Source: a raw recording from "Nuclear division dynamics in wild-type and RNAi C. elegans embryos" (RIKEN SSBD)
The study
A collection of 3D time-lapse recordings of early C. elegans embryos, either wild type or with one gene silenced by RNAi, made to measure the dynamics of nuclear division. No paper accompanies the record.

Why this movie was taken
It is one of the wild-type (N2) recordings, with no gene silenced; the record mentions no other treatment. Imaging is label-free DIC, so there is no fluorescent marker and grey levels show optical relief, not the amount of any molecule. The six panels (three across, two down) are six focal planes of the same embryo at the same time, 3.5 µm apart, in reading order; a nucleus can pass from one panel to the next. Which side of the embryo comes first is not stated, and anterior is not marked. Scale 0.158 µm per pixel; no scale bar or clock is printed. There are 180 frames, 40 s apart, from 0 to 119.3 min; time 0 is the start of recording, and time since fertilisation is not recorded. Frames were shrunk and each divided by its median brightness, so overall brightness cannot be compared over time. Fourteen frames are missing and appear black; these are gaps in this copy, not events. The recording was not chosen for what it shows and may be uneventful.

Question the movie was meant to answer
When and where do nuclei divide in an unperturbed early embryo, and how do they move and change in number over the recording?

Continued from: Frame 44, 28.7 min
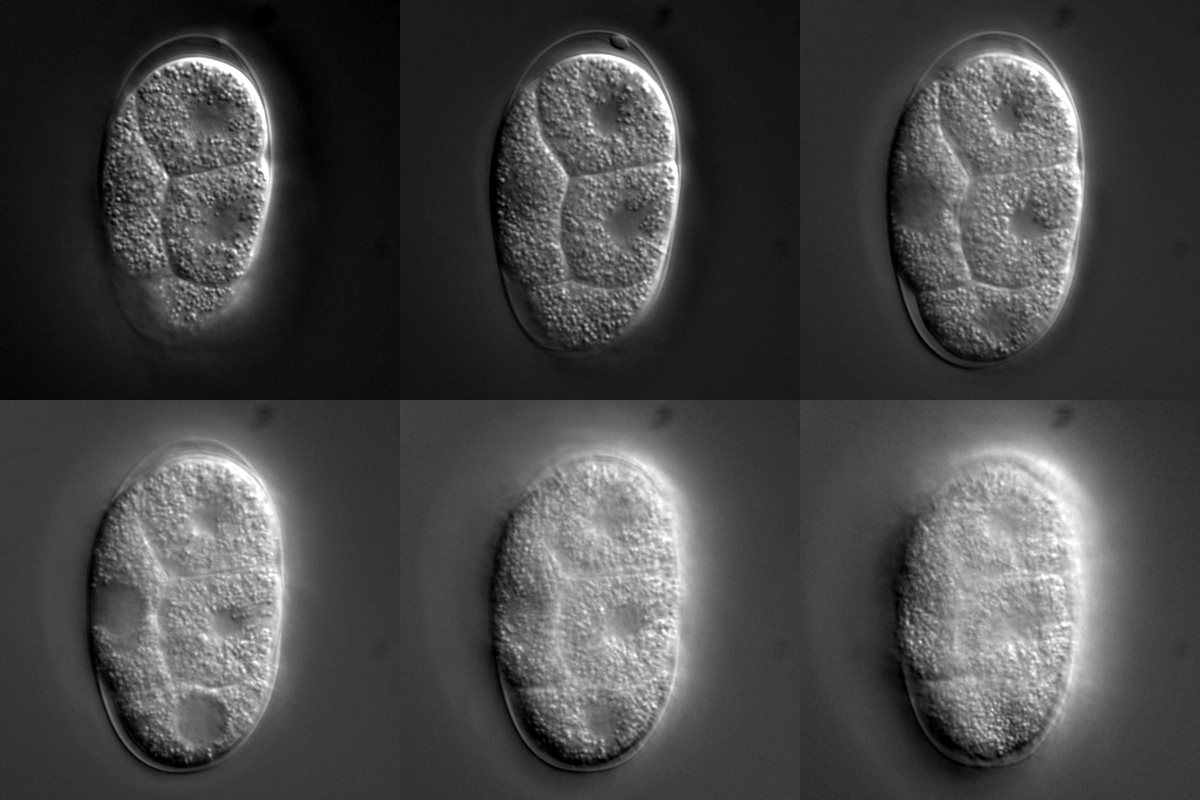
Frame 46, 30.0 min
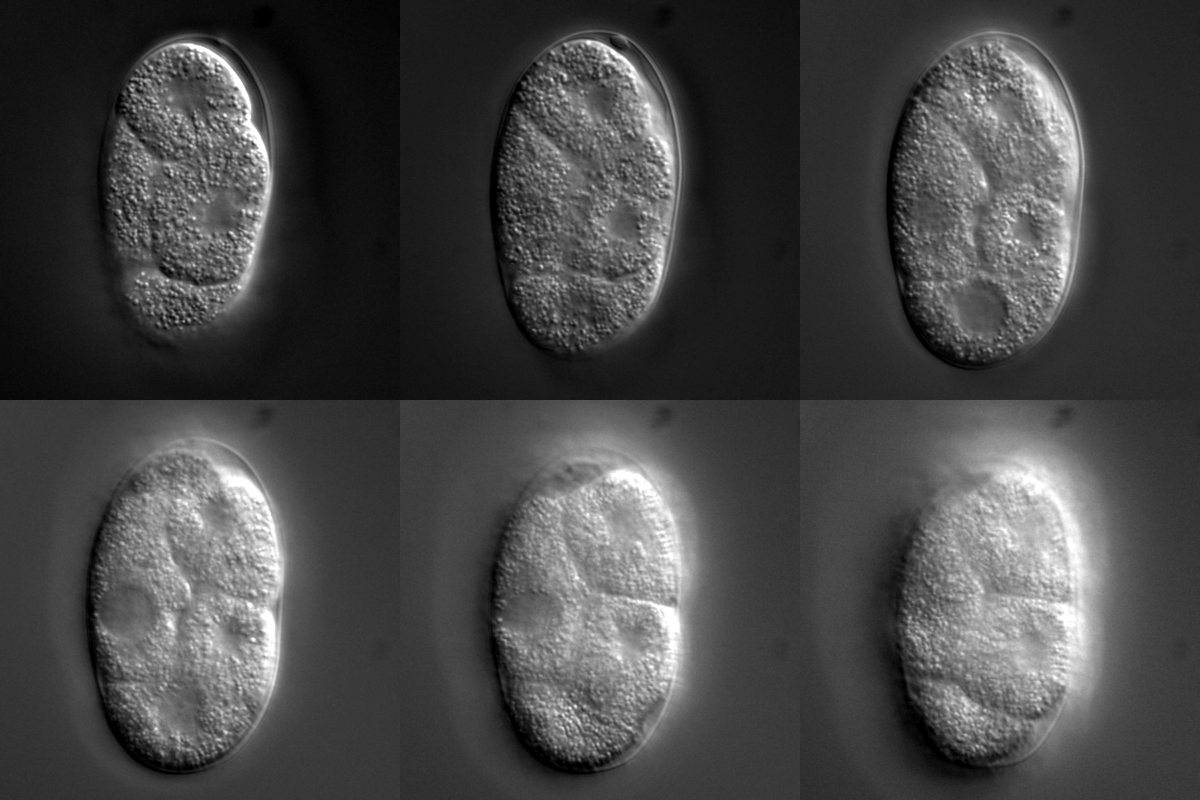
ABa and ABp have gone through anaphase and are dividing left–right, and their spindles are skewing in the same direction. From 29.3 min, ABa fills the anterior end in the first planes but retreats from it in the deepest ones. By 30.0 min, the dorsal notch between ABa and ABp has moved anteriorly in the first plane, while their boundary has shifted posteriorly in the deep planes. In wild-type embryos the left daughters move anteriorly, driven by chiral actomyosin flows, so the first planes probably show the left side, with future ABal and ABpl.

In the middle planes, ABa and ABp have narrowed as EMS bulges between them. This probably marks furrows cutting nearly parallel to the focal planes, so closure cannot be judged. The clearings through depth support the earlier end-on spindle reading.

EMS and P2 still have intact nuclei, keeping AB ahead. EMS's nucleus has rounded and moved inward; P2's now appears sharpest one plane shallower and lies more ventrally, perhaps carried by the turning cells.

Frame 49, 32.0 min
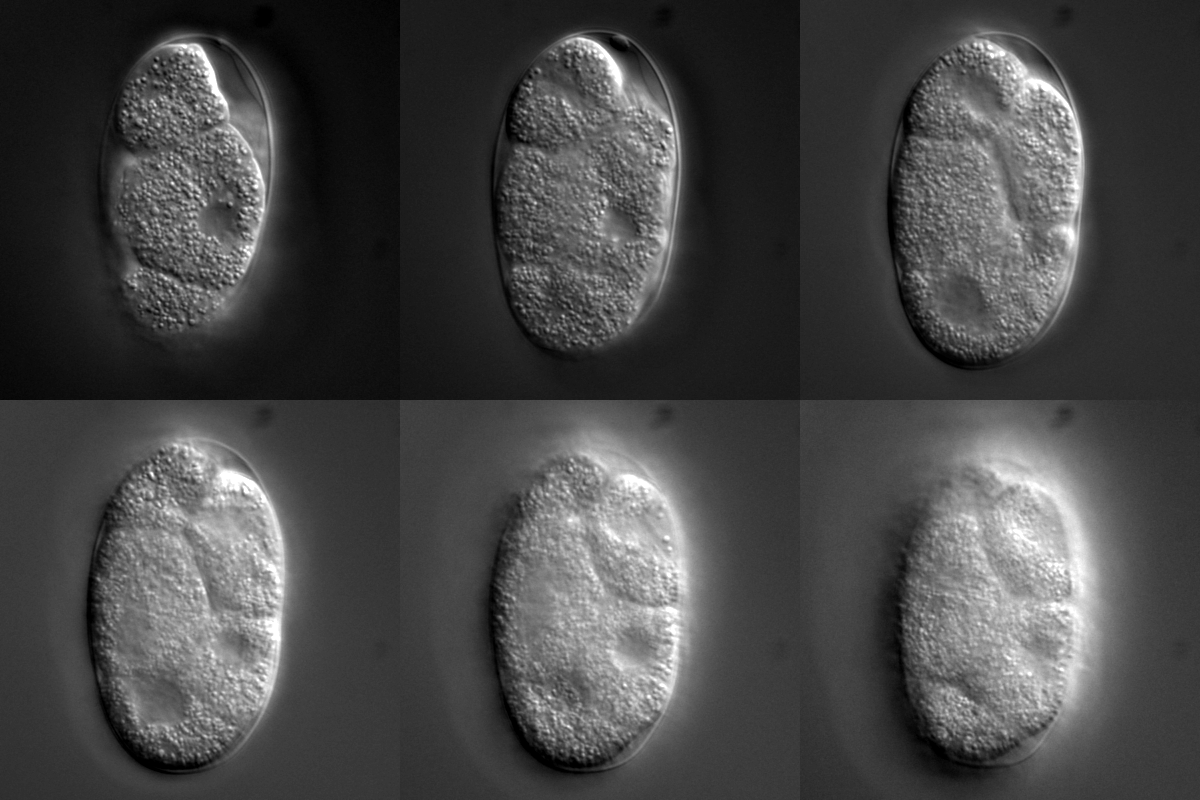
ABa and ABp have separated into left and right daughters, and EMS has now entered mitosis, so the embryo has reached the six-cell stage. From 31.3 min, a notched boundary in the middle planes separates ABal at the anterior end from ABar, which lies dorsal and posterior to it. ABal thus keeps the anterior lead gained during skewing, supporting the reading of the first planes as left. Final abscission cannot be judged.

ABpl's nucleus sharpens near the left surface and ABpr's is visible deeper, indicating telophase exit and envelope reassembly.

EMS's round nucleus is still present at 30.7 min, faint by 31.3 min and gone by 32.0 min, with granules filling its place. Its envelope probably broke down about four minutes after those of ABa and ABp. In other work, P2's Wnt and MES-1/SRC-1 signals orient EMS's spindle along the anterior–posterior axis, but no spindle is resolved yet. P2's nucleus remains visible, making it the last to divide in this round.

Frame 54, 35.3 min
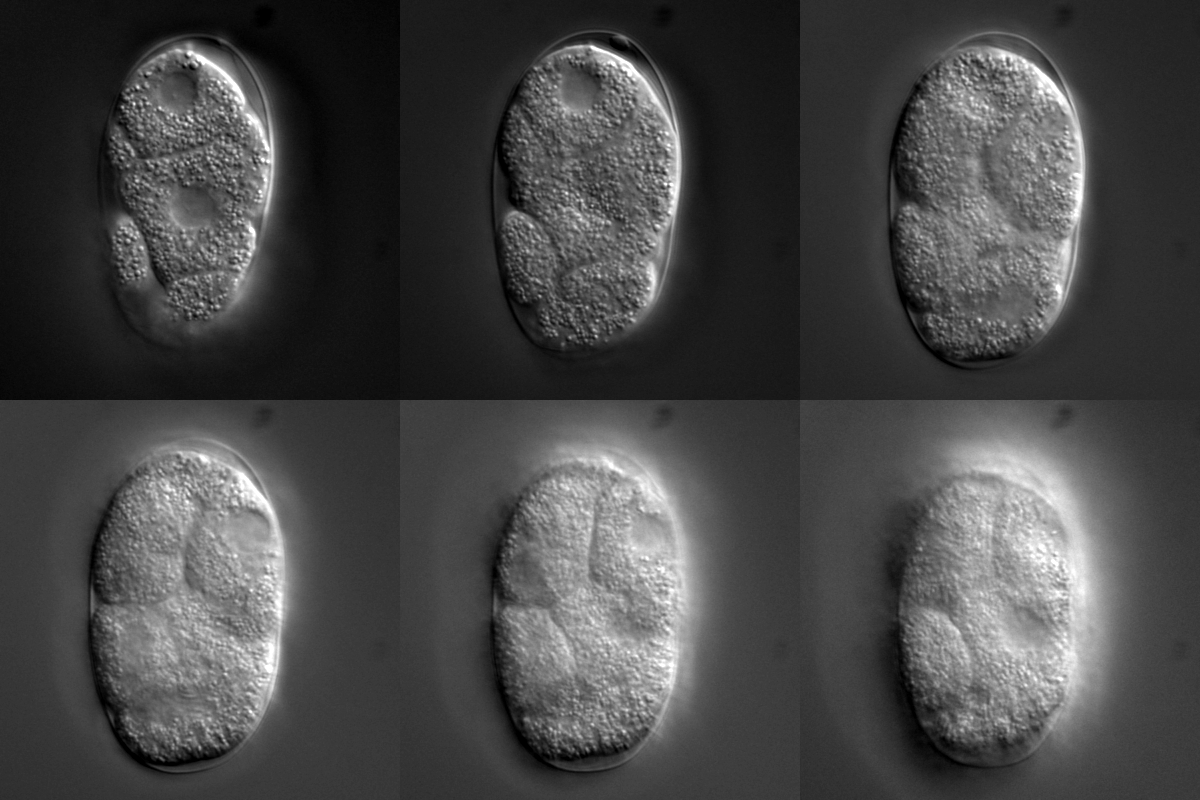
EMS has divided along the anterior–posterior axis, bringing the embryo to seven cells. Its ventral surface notches by 33.3 min, about two minutes after its nucleus faded. By 34.0 min boundaries outline anterior MS and posterior E, and by 35.3 min E is a distinct rounded lobe in both shallow and deep planes. This furrow supports an axial EMS spindle, though the spindle itself was never resolved. In other work, Wnt/MES-1 signals from P2 also lower nuclear POP-1 in E, committing it to endoderm; DIC cannot show this.

The AB daughters have moved into interphase: ABal and ABar now have clear nuclei, and ABpl's has enlarged and moved ventrally toward the cell centre, compatible with microtubule-based centring. ABal and ABar fill much of the anterior dorsal gap, probably by relaxing after cytokinesis.

P2 has not divided. Its round nucleus has faded into a flatter, more dorsal clearing, so it may be entering mitosis, but breakdown is not certain.

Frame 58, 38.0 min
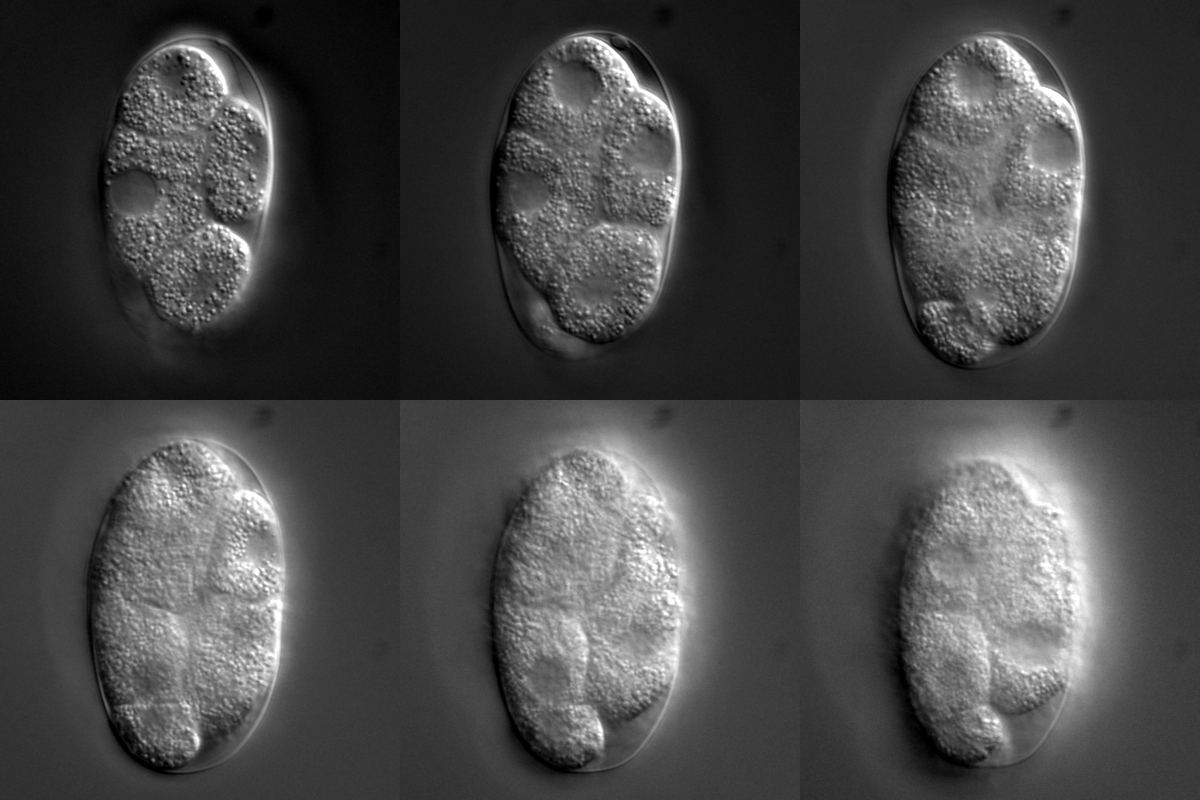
P2 has divided, bringing the embryo to eight cells and completing the round that ABa and ABp began. A cleft opens at the posterior end by 36.0 min, and by 37.3 min a small cell, P3, is distinct from the larger, more dorsal C. This supports the suspicion that P2 was already in mitosis. P3 lies directly behind E; in other work, reversed P2 polarity, dependent on MES-1/SRC-1, places the germline daughter beside the gut precursor.

E's nucleus is now evident and MS shows a faint clearing, while the four AB granddaughters keep intact interphase nuclei.

The embryo also seems to roll about its long axis: ABar's nucleus moves from deeper to shallower planes, ABpl's shifts toward the former ventral edge, and E leaves the first planes. The cells probably turn together inside the shell, so earlier shallow-equals-left positions are now oblique. The widening notch between ABal and ABar may reflect this turning or cell rounding.

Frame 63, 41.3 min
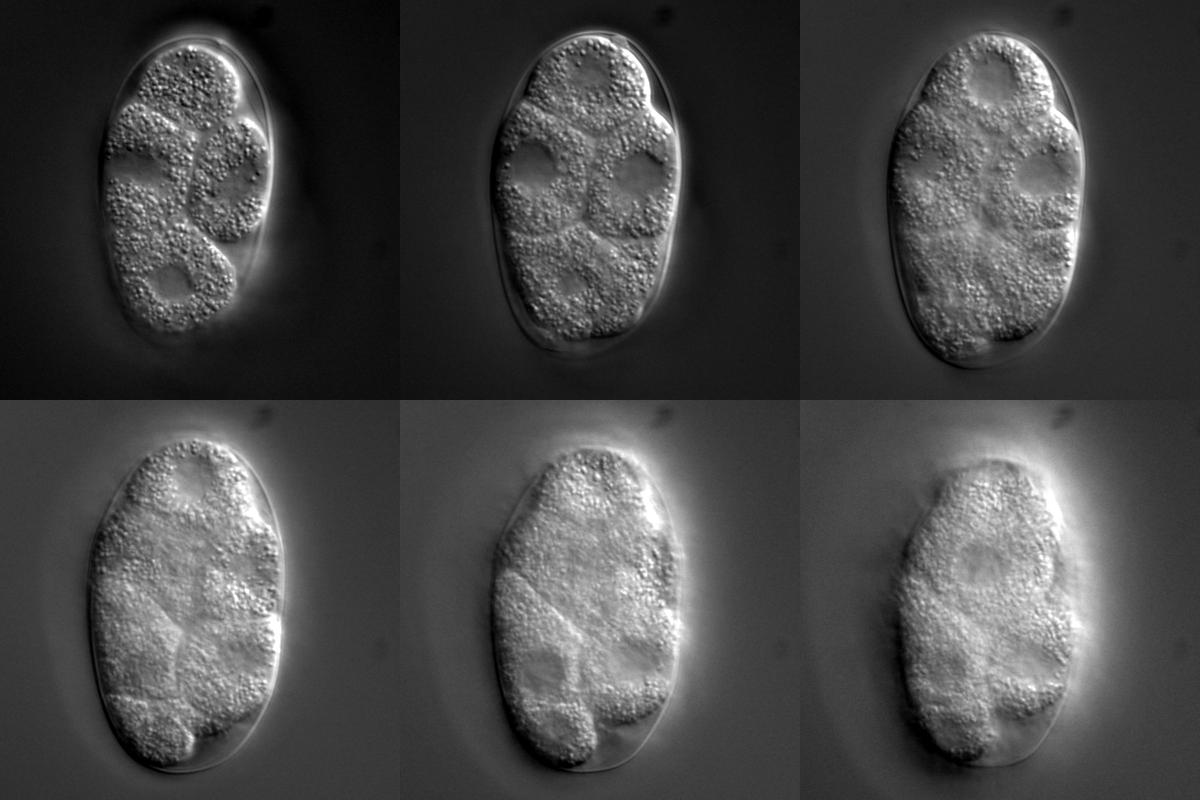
The embryo still has eight cells, but it has rolled far enough about its long axis to show its dorsal side first, and its AB cells are probably starting the fourth round of mitosis. ABar's nucleus and then ABpr's rise to shallower planes, while ABpl's settles deeper and P3 leaves the third plane. The first planes now show ABal, ABpl, ABar and C, and the deep planes hold MS, E, P3 and ABpr. This coordinated shift supports whole-embryo turning inside the shell, though its cause is not visible.

C's nucleus sharpens into a round clearing, MS's becomes large in the deepest plane and P3's appears, so these later-dividing lineages are in interphase.

ABpl and ABar had large, smooth nuclei at 40.0 min; their margins are now blurred and irregular, suggesting envelope breakdown is beginning, about 14 min after their mothers'. Deeper clefts between these cells fit mitotic rounding. ABal's nucleus remains distinct, and no furrow has formed.

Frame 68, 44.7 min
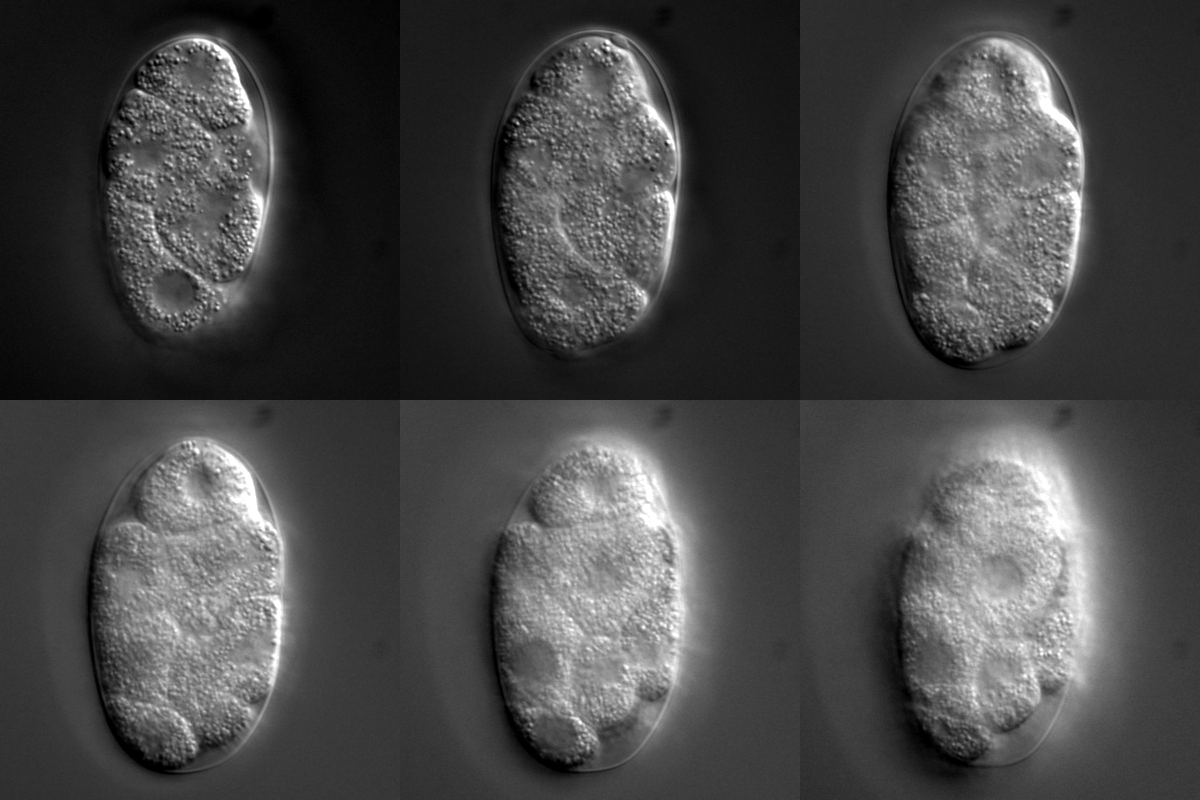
The AB granddaughters have moved into the fourth mitosis, while MS, E, C and P3 stay in interphase. By 42.7 min the shallow cell probably identified as ABar has lost its nuclear outline, and a broad granule-poor band, probably its spindle region, runs obliquely through it. By 44.0 min this cell reaches farther posteriorly, curving the boundary with C, and at 44.7 min its outer surface is notched. This fits anaphase elongation and an early furrow, although the notch could partly be a neighbour contact.

ABpl's nucleus has also given way to a small, ragged clearing. ABal's sharp nucleus fades by 42.7 min, slightly later, then is replaced by small clearings at several depths, suggesting a spindle tilted along the viewing axis. ABpr, deep near the posterior end, keeps pace: its nucleus broadens and loses its margin by about 42.7 min, a cleft cuts its outer surface at 44.0 min, and at 44.7 min that cleft is deep beside a rounded cell with its own clearing, so ABpr is probably well into cytokinesis. The ABpl–ABar boundary blurs as the cells shift, so completed divisions cannot be counted.

C, E, MS and P3 retain visible nuclei, continuing the lineage-specific timing in which AB cells divide first.

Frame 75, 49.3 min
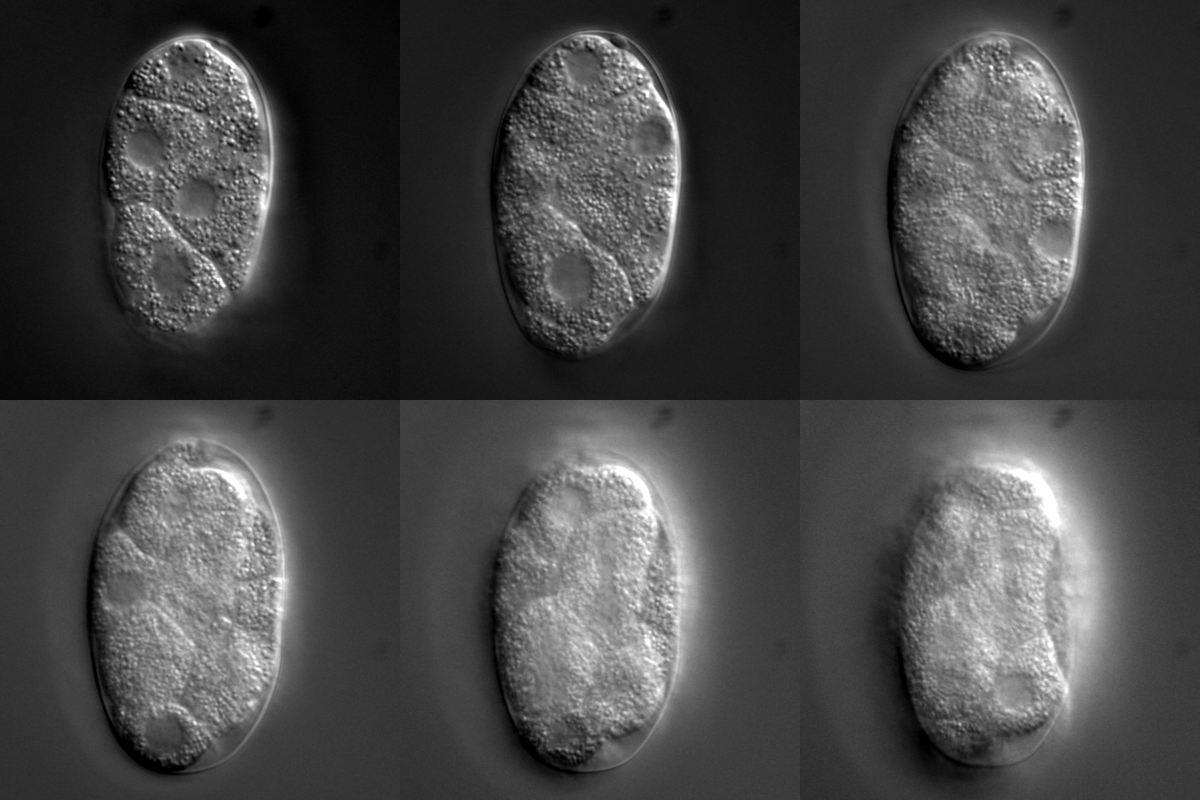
The AB lineage has completed its fourth mitosis, and MS and E have now entered theirs, so the embryo is probably at the 12-cell stage. New round nuclei appear in the shallow AB daughters by 46.0 min and enlarge into sharp circles by 48.0–49.3 min. About eight AB nuclei can be tallied through the planes, although not every boundary or sister pair can be traced. The anterior notches flatten as these cells spread, probably because cortical tension falls after cytokinesis.

MS's deep nucleus is sharp until 46.0 min, fades over 46.7–48.0 min and is absent at 49.3 min. The neighbouring nucleus, probably E's, blurs around 48.0 min and is then lost, so E probably follows MS closely. Both enter mitosis some 14 min after EMS's furrow; neither has clearly divided. The nucleus persisting deep at the posterior is probably an ABpr daughter's.

C's nucleus enlarges but remains intact, as does P3's, so these P2 descendants still lag.

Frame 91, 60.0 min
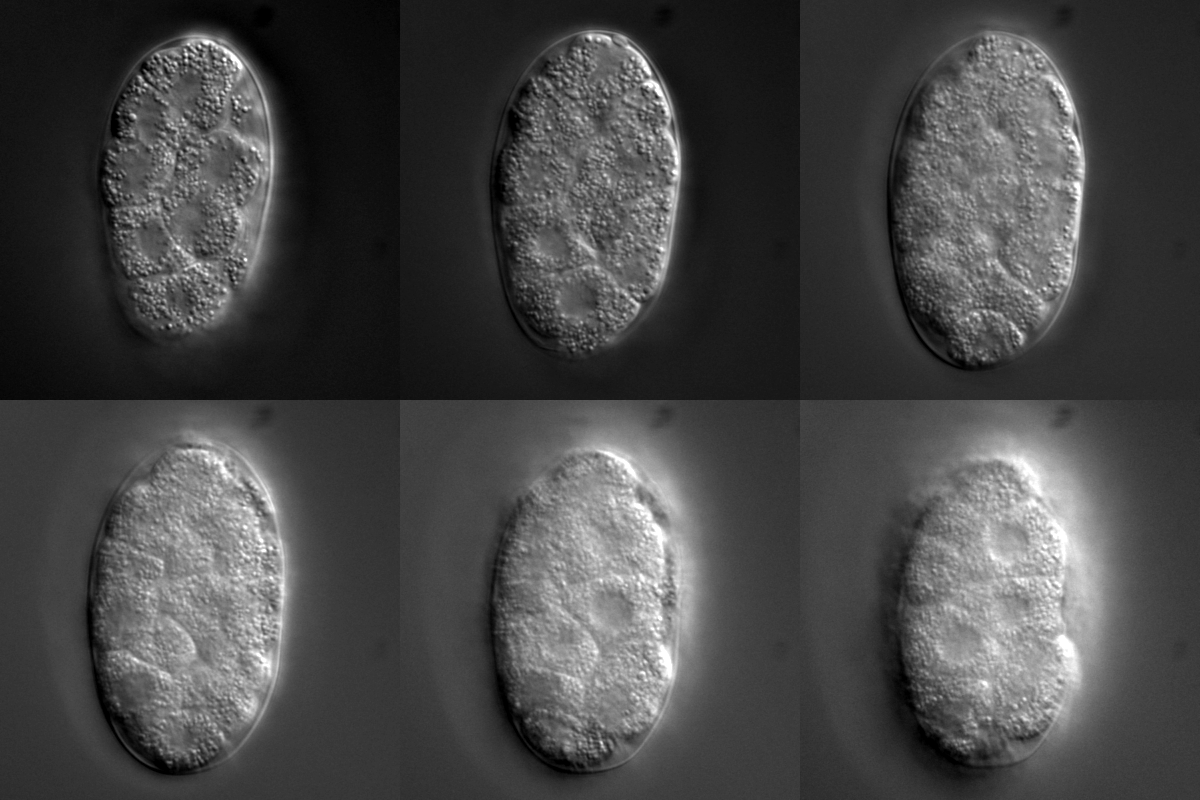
C has completed its division along the anterior–posterior axis, and the eight AB cells are now in their fifth mitosis. C rounds up around a large nucleus at 51.3 min. By 52.7 min an elongated granule-poor band, probably its spindle, lies along the long axis, and by 54.7 min a deep furrow separates anterior Ca from posterior Cp. Both carry round nuclei by 58.0 min.

MS and E have probably also divided, ahead of C: a new boundary crosses the deep anterior region by 50.7 min, a rounded cell with an elongated clearing appears in E's region by 51.3 min, and small nuclei then enlarge in both, although individual sisters are only tentatively assigned.

The AB nuclei stay large and sharp to about 56.0 min, blur by 58.0 min and are mostly ragged clearings at 60.0 min, about 15 min after their mothers' division. One shallow AB cell now has two clearings, suggesting anaphase or telophase. The embryo is thus leaving the expected 15-cell stage, but the exact count is uncertain.

P3's nucleus is broad and clear to 57.3 min, loses its sharp edge at 58.0 min and has faded by 58.7–60.0 min, so P3 probably enters mitosis with these AB cells and after C, the last of the eight-cell-stage blastomeres to do so. No D–P4 boundary is certain yet.

